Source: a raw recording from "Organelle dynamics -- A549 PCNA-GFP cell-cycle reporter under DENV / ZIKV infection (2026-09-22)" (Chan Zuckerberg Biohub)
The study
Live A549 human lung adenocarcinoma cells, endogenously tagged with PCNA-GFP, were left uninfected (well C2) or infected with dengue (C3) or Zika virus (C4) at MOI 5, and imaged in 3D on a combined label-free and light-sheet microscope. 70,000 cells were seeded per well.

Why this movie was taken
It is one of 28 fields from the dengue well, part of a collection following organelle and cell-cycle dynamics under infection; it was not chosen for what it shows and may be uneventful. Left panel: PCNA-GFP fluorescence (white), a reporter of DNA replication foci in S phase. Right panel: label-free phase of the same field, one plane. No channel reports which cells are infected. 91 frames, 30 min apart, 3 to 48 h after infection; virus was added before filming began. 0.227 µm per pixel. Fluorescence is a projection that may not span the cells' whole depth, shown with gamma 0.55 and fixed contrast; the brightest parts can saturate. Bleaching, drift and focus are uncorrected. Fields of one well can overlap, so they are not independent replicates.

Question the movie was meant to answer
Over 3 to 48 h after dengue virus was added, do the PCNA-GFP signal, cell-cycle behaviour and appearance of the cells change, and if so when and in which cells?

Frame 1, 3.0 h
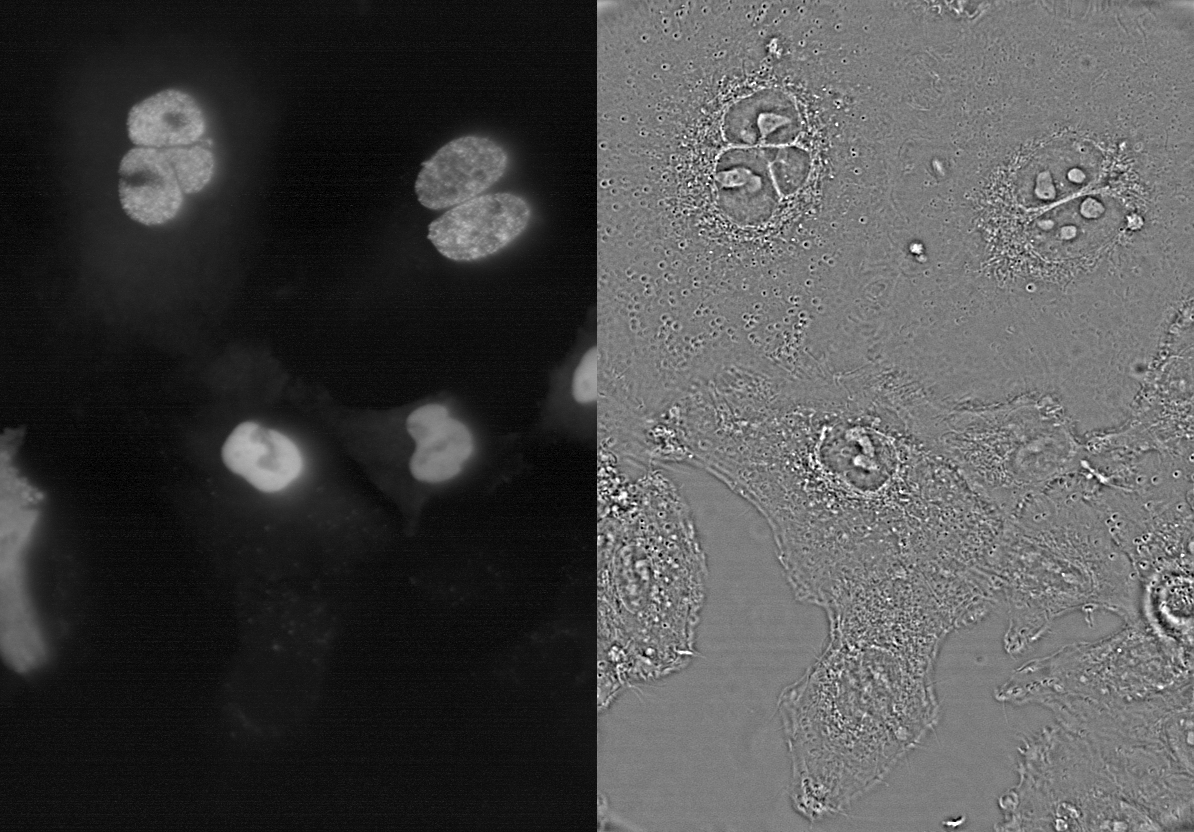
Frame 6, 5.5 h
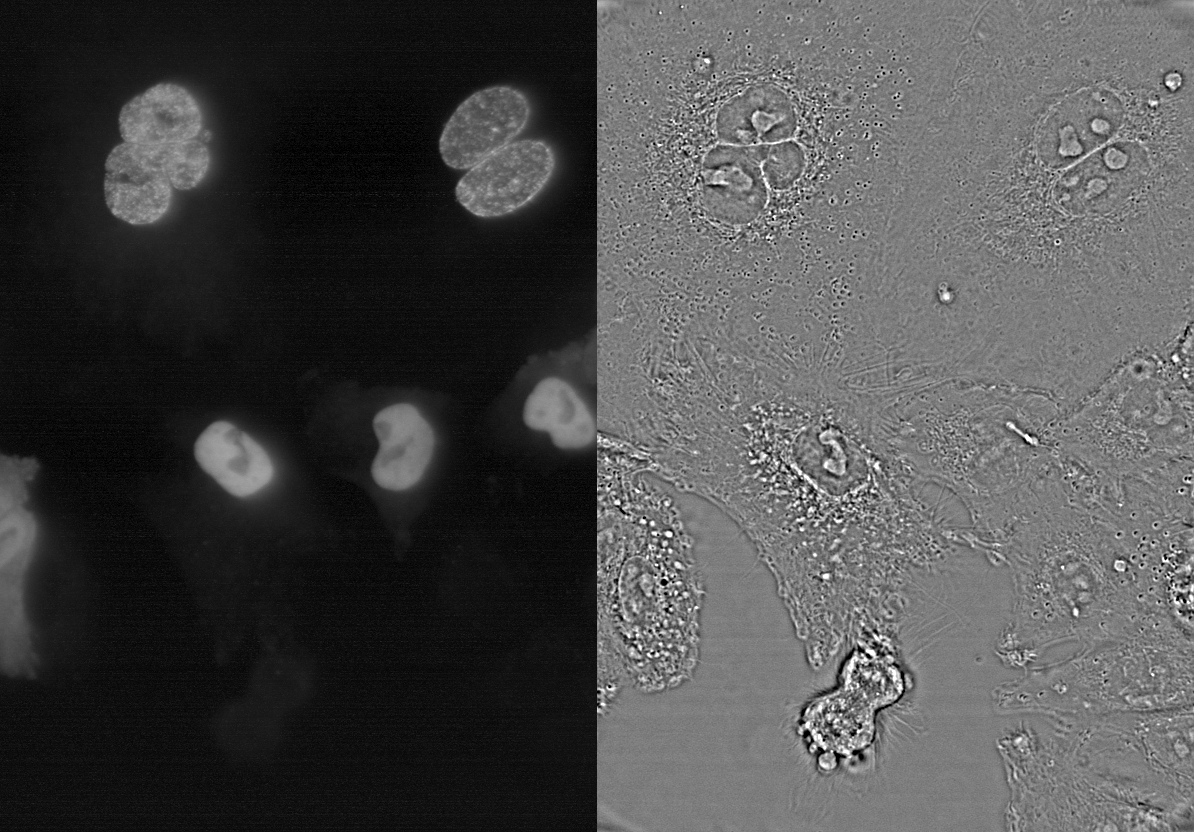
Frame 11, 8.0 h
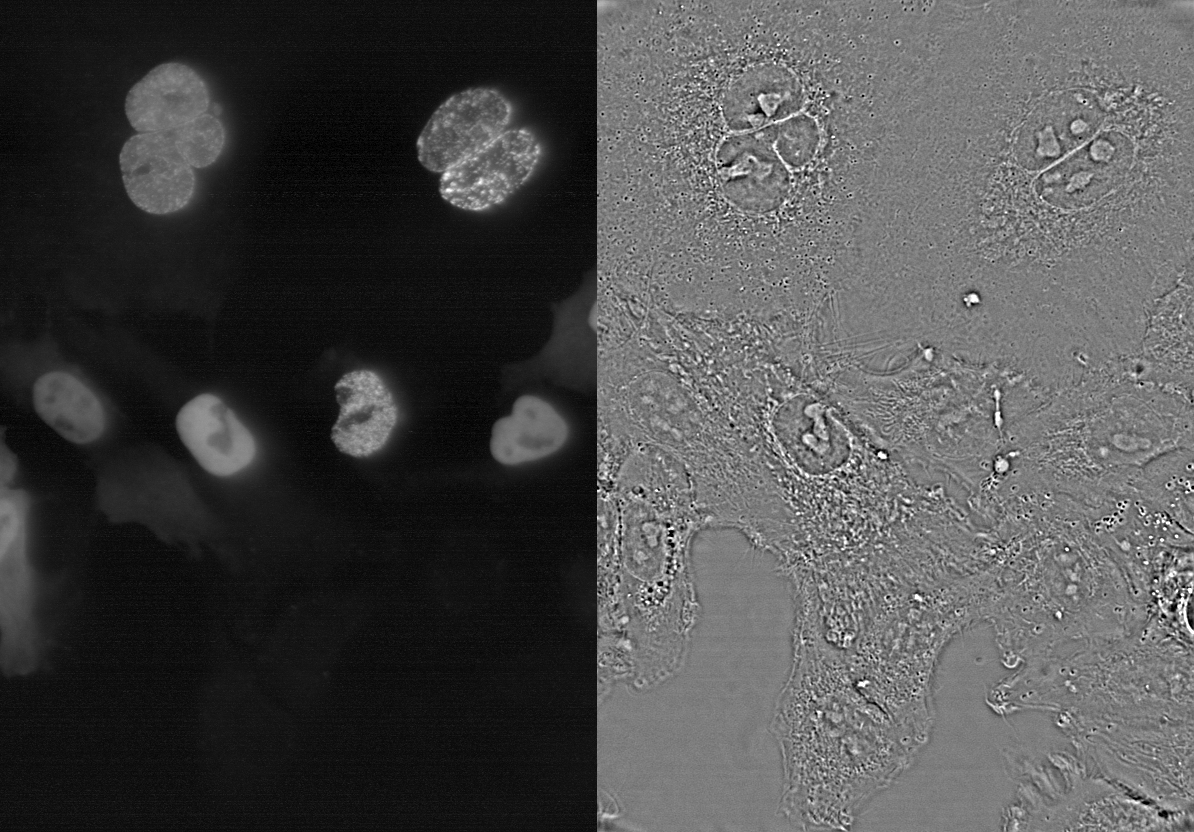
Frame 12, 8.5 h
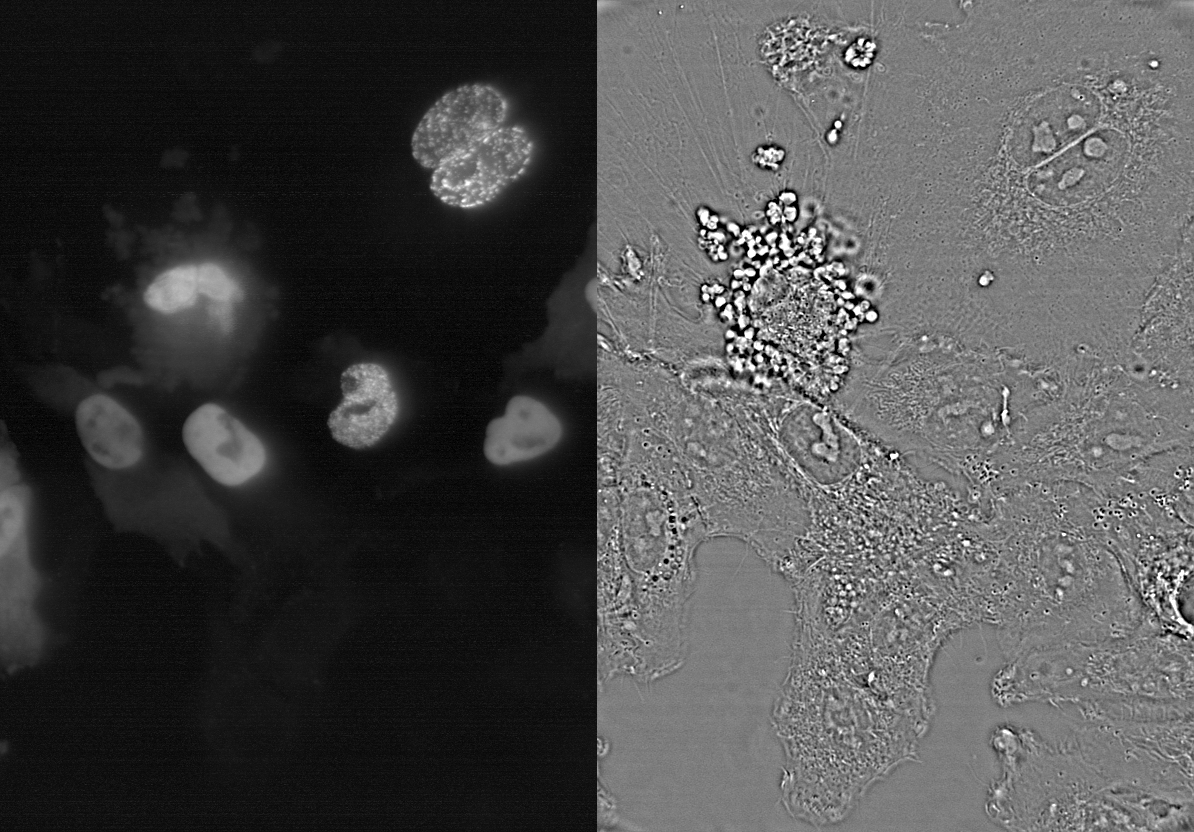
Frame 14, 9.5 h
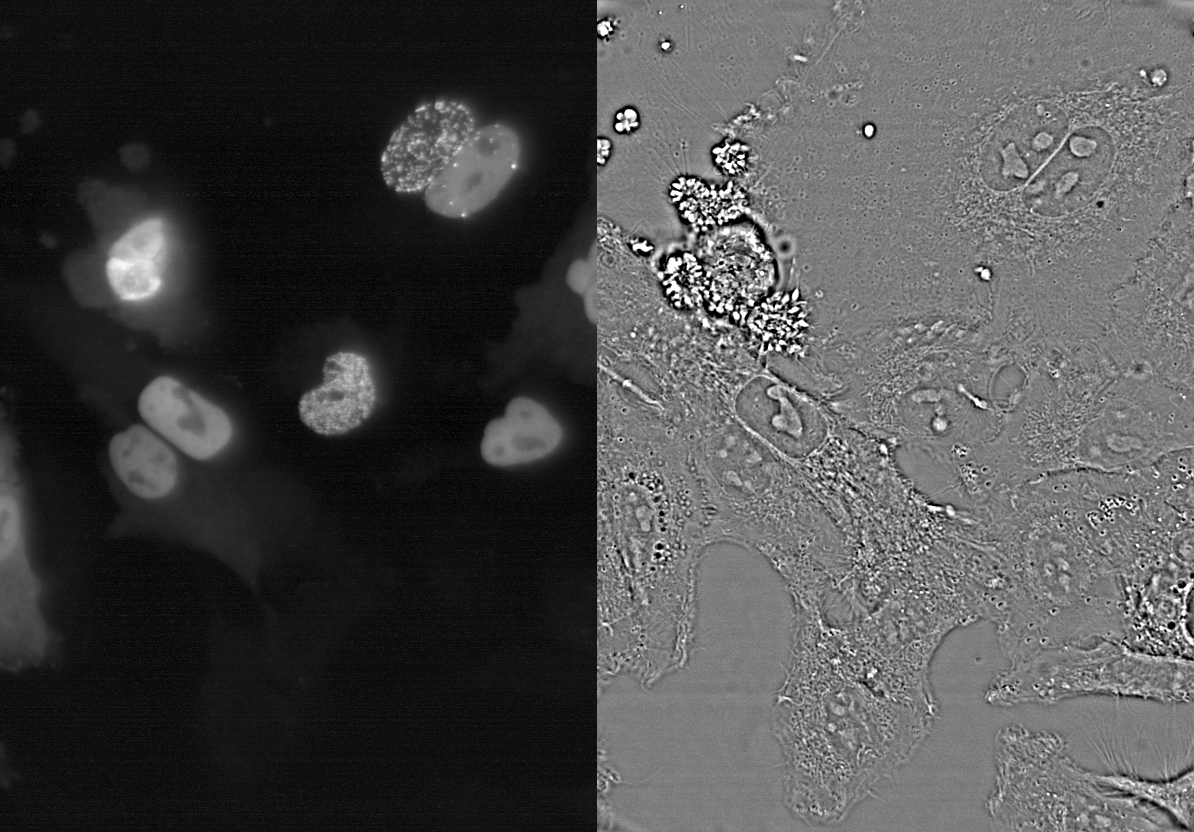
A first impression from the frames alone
Death falls mainly on cells with high PCNA-GFP while dim neighbours keep dividing. Seen: nearly all initially bright cells become corpses by 48 h, while many dim cells stay spread and dim cells divide at about 5.5, 19.5, 27, 28 and 37.5 h. A few dim cells also die, at 44.5 h and probably 47 h. The earlier comparison found bright cells surviving in uninfected fields. Inference: GFP level may mark a subclone or state more permissive to dengue, or light absorbed through GFP may combine with infection. Infected cells are unmarked and there is one well per condition.

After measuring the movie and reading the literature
Tagged cells die more often under dengue
In three dengue fields 21 of 33 cells carrying the green PCNA tag were dead at 48 h against 16 of 50 cells without it, but one field carries most of this difference, a third of the untagged cells die too, and no test here shows the cause.

What could not be tested comes first. No cell is marked as infected, each condition is one well, no well was kept dark, and only three dengue fields were examined. The cause of any difference is therefore open.

What is seen is a mixed culture. Nuclei either carry strong GFP or essentially none, with a more than tenfold gap at 3 h here and in two uninfected fields. Untagged cells divide, so they presumably contain ordinary PCNA; 'bright' and 'dim' mean tagged and untagged, and the record does not mention the mixture.

At 48 h in this field 7 of 9 tagged and 6 of 22 untagged cells were dead. Over three dengue fields the figures are 21 of 33 and 16 of 50, an odds ratio near 3 (1.3-8.0). The claim that death falls mainly on tagged cells is thus softened: a third of untagged cells die, some by 25-33 h, a third of tagged cells survive, and a tagged cell divides at 15 h.

The evidence against is substantial. Six of the seven tagged corpses here form one cluster. Without this field the comparison is 14 of 24 against 10 of 28, p=0.16. Counting same-tag neighbours as one unit gives p=0.023 with this field and 0.17 without. The single Zika field leans the same way, 6 of 9 against 5 of 18, p=0.10. GFP level among tagged cells did not predict death. Deaths at 8.5-23 h involve multinucleate or lobed nuclei and may not be viral.

In two uninfected fields no tagged corpse was seen beside 30 live tagged nuclei, so tag and illumination alone do not appear lethal.

Could the data handling produce this? The fluorescence projection may miss depth, and bleaching and leakage dim corpses, so tag status of 7 corpses is uncertain; the direction survives every threshold tried. Projection can merge stacked corpses, and corpses floating out of the one phase plane can be missed, whichever their tag. Fields are excerpts, so cells entering or leaving were not followed. Averaging is not involved. None of these explains the control difference, but non-blind marking could inflate the effect.

A less tolerant tagged subpopulation and chance clustering are about equally likely; light combined with infection is not excluded. The nearest paper opened shows edited A549 clones without RIG-I dying of Zika; whether tagged cells have any such defect is unknown. New here is only the within-dish count. A blind count over all 84 fields, endpoint dengue staining by tag status, and a dark infected well would decide.

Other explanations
(1) Chance, clonality and clumping, about 40%. For: without the main field p=0.16-0.17; six tagged corpses in one cluster; neighbours may be kin or infect each other. Against: same direction in 4 of 4 infected fields; three-field unit-permutation p=0.023, though those units are only distance-based. (2) Light absorbed by GFP combining with infection, about 15%. For: tagged deaths seen only in infected wells; blue light affects PC3-GFP motility at high intensity (PMC8718804, a check, no GFP-null comparison). Against, weakly: GFP level did not separate dying from surviving tagged cells (12 versus 9), a small test. Needs dark wells; could not be run. (3) High PCNA or S phase makes cells permissive, about 3%. Against: GFP-null cells divide, so must make untagged PCNA (inference); cell-cycle phase did not affect early dengue RNA load in Huh7 (PMC5826272). Contributory, not scored: mitotic failure of multinucleate tagged cells for the 8.5-23 h deaths (but lobed tagged cells survive in uninfected C2_0213); scoring bias, because marking was not blind; division of live untagged cells, which dilutes their dead fraction.

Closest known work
Nearest opened: PMC7349056: A549 lacking RIG-I die of Zika while wild type do not. Same: A549, flavivirus, edited cells dying more. Differs: deliberate innate-immune knock-out, separate cultures, low MOI over days, no PCNA tag, no dengue. What is left as new is only the within-dish comparison of tagged and untagged neighbours under dengue, as a count. PMC5826272 (opened): strong cell-to-cell variation of dengue and Zika RNA in Huh7, no effect of cell-cycle phase on early load; no fate tracking or tag. PMC8718804 (opened): blue light and PC3-GFP motility; no virus. PMC3966871 (opened): dengue-2 proteomics of A549; returned passages held nothing on single-cell fate or PCNA level. Abstracts only: PMC7290589, interferon restricts Zika in A549; PMC9682998, interferon protects bystander A549, other viruses; PMC8402812, review of infection variability. Nothing retrieved compares death of tagged and untagged cells in one dish; the searches were few and matched titles and abstracts.

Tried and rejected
Phase roughness inside and outside GFP area: rises in GFP-null area of an uninfected field too, so not used as evidence of death. Thresholded GFP object counts: objects merge and split, not usable as cell counts. Graded GFP effect: no support, 12 versus 9 cells. Close-up sheet returned no picture, so event times rest on checks and the supplied sheets. Threshold sweep and neighbour-unit permutation: the effect survives for three dengue fields but not without the main field. Not possible: hazard over all fields, blind scoring, infection staining, dark wells. Only 3 dengue, 2 uninfected and 1 Zika field were examined.

